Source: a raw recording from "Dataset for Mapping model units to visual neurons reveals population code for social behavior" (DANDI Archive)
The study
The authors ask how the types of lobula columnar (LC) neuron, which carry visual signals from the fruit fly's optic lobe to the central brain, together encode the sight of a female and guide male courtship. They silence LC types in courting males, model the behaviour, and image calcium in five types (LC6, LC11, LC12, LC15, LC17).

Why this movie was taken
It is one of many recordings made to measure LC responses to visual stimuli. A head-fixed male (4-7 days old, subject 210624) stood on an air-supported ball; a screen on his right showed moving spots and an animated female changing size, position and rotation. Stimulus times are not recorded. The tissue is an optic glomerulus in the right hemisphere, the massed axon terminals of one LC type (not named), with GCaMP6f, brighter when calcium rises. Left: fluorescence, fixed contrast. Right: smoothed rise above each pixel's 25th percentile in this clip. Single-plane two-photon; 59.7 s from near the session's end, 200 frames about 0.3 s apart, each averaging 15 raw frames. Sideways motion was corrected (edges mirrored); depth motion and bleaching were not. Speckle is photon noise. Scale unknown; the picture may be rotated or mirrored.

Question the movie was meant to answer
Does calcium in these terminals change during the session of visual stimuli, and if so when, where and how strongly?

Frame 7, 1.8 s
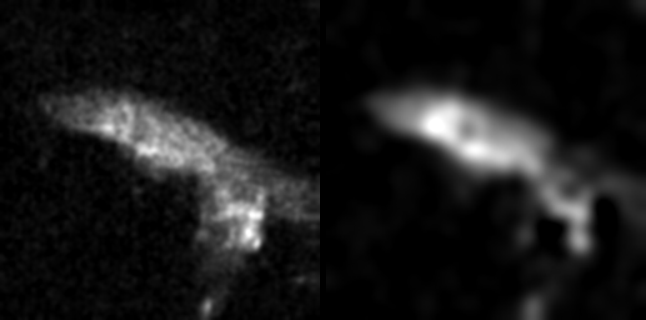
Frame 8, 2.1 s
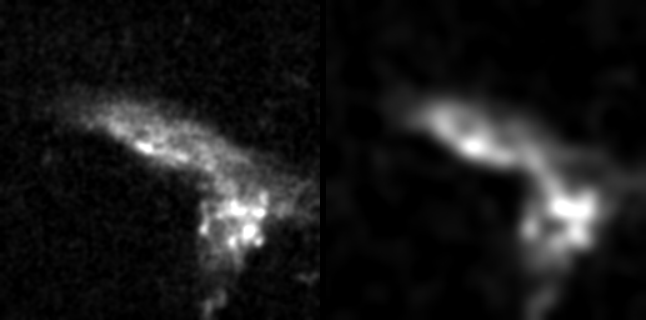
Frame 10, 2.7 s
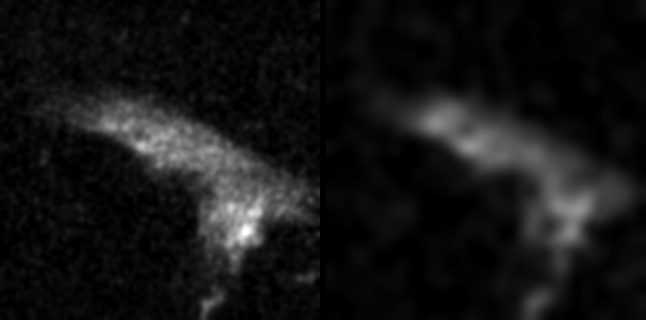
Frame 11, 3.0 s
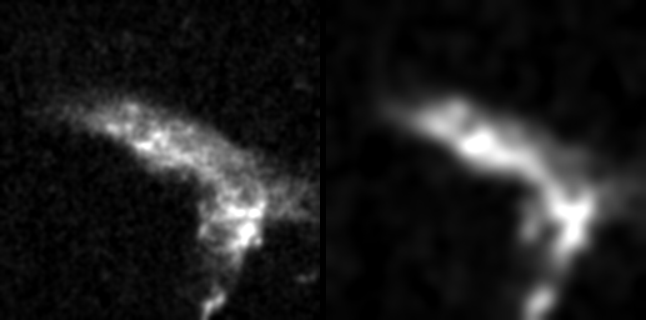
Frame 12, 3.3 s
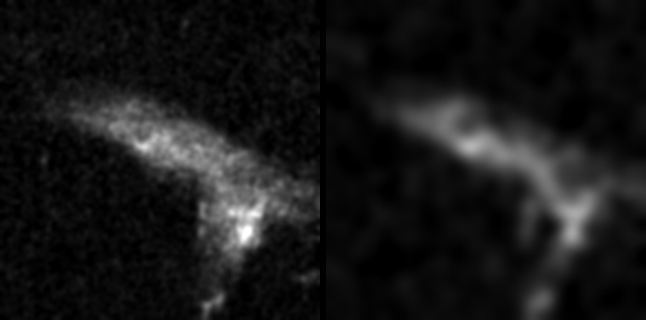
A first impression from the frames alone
Two alternating, repeatable sets of boutons within one LC glomerulus. Seen: near 2-3 s and at 24.6 s the same margin hotspot, bridge into the lobe, flank punctum and lobe puncta light up. At 13.5-15.3, 39.0 and 49.2 s a different chain runs from the lobe's shoulder to its tip, with two band strands. Earlier notes give pattern correlations of 0.66-0.83 within a set and none between sets. Known: axons of one LC type mingle in a glomerulus with little light-level retinotopy. Inference: separate groups of axons, perhaps with different receptive fields, take turns. Averaging the glomerulus into one trace would hide this. A family-specific depth offset is the main rival.

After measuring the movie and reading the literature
Different nerve endings in one cluster take turns
In one fly's cluster of nerve endings from a single visual cell type, five bright events fell into two different fine patterns (2 and 3 events), probably because different cells of that type were active; the cause was not tested in that fly.

What is missing comes first. There is no structural channel and no stimulus timing, so neither depth nor stimulus can be tested directly, and the main movie is one fly with five events.

Each LC type sends many axons into one optic glomerulus. Their dendrites map visual space, but in the glomerulus most types' boutons intermingle (Wu 2016), and the source paper sums the whole glomerulus. The first reader noticed that it does not always light up in the same way.

That is correct. Five of five events fall into two groups: A near 2-3 s and 24.6 s, B near 14-16, 39 and 49 s. With depth-matched baselines, fine detail correlates at 0.84 within A, 0.53-0.69 within B and at most 0.09 between them. Five hand-picked events cannot give p below 0.1. The order is A, B, A, B, B, and an intermediate pattern at frame 44 makes two a minimum.

Depth is the serious rival. It differs on average between A and B, but the ranges overlap, and at matched depth same-pattern frame pairs correlate at 0.65 (n=23) against 0.23 (n=22). Shift, rotation and scaling fail. Frame averaging and smoothing could merge axons or hide intermediates but not create repeats; the single plane and short excerpt limit how many groups are visible.

One of five other movies, rec_16055797, supports the general idea. Two patterns exchange in step with the published animated-female sweep: 9 of 9 turns and 9 of 9 starts, 8 of 8 each outside the pass that supplied the templates; fit r=0.82, constant periods at most 0.45. Position, size and rotation sweeps share this timing, so the parameter is unknown. One control went against me: texture outside the glomerulus predicts the swap at 0.68-0.69. It falls to 0.22 far from the glomerulus without the upper-right quadrant, and to -0.11 in the far left. One outlying process brightens with only one pattern, and no tissue pixel darkens by 5% in either. That looks like different axons being active, but movement into focus is not fully excluded. The other four movies were not testable.

Seen: recurring, distinct patterns in two flies. Inferred: different axons or mixtures of axons. Untested: which stimulus parameter selects them, and whether the groups are separate.

Morimoto 2020 already mapped focal receptive fields in putative LC6 boutons, so the biology is expected. What I did not find in print is whole patterns recurring and exchanging during courtship-type stimuli. The practical lesson is that a summed trace probably discards information. Interest is moderate.

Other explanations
1. Depth or local deformation specific to each pattern, about 12%. For: mean depth differs in the main movie and depth excursions precede A1 and B1; outside texture predicts the swap in the second fly (0.68-0.69). Against: separation at matched depth; no darkening and no effect in empty background. The index sees one motion mode and may be biased by light from active tissue; a tilt is not excluded.

2. Sideways shift, rotation or scaling of one pattern, under 5%: best match 0.67 against 0.90 for repeats.

3. One pattern at different strengths, under 3%: bright A and bright B are uncorrelated in fine detail.

4. Two cell types or neighbouring neuropils in the labelled tissue, about 5%: A and B differ inside the lobe alone, but the type is not named.

5. More than two patterns or a continuum, about 50%, compatible with the best explanation: frame 44 and smoothly falling NMF errors.

Processing: averaging 15 raw frames and smoothing blur the patterns and merge axons, so they could hide intermediate states faster than 0.3 s, but cannot create recurring zero-shift patterns. Rigid registration leaves depth and elastic motion. A single plane may show only part of each axon group. A 60 s excerpt can make a few groups look like exactly two. The left fluorescence panel was used, so the display baseline is not the cause.

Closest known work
Nearest: PMC7744102 (Morimoto 2020; opened). GCaMP in putative LC6 boutons in the glomerulus; about 30% of bouton ROI maps show focal responses, so a single LC6 receptive field is at most about 20 degrees; coarse axonal retinotopy by EM. Same: different boutons in one LC glomerulus answer different places. What is left as new: whole fine patterns that recur and exchange, with timing like an animated-female sweep. That is a new view of a known property.

PMC5293491 (Wu 2016; opened): single LC axons mostly spread through the glomerulus, intermingled, little retinotopy (LC9 and LC10 excepted). Anatomy agrees; no such activity patterns in the passages read.

PMC9849133 (2023, 'Synaptic gradients transform object location to action'; opened): object location is theoretically encoded by which cells of a type are excited; some types keep axon topography. Differs: synaptic gradients onto targets.

PMC9651947 (2022, population code; opened by keyword): volumetric imaging with glomerulus masks; no within-glomerulus result in the passage found.

PMC8270923 (Xenopus olfactory glomeruli; abstract only): different presynaptic activity patterns within single glomeruli; another system.

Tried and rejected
Single bright puncta outside tissue as depth markers: unreadable; replaced by a held-out regression. Shift, rotation and scale to turn A into B: failed. Peak events in all six movies: too few comparable events in four; rec_16055767 frame 28 has a strongly negative lobe and looks like depth movement, so it was not counted. In rec_16055797, the biggest events 22 and 178 resemble each other (0.56) and neither sweep pattern, and were not part of the swap. A 10 s recurrence in the main movie: faint. Outside texture as a movement control in rec_16055797 came out against me (0.68-0.69) and was traced mainly to labelled processes. First run on other movies crashed on a coding error.

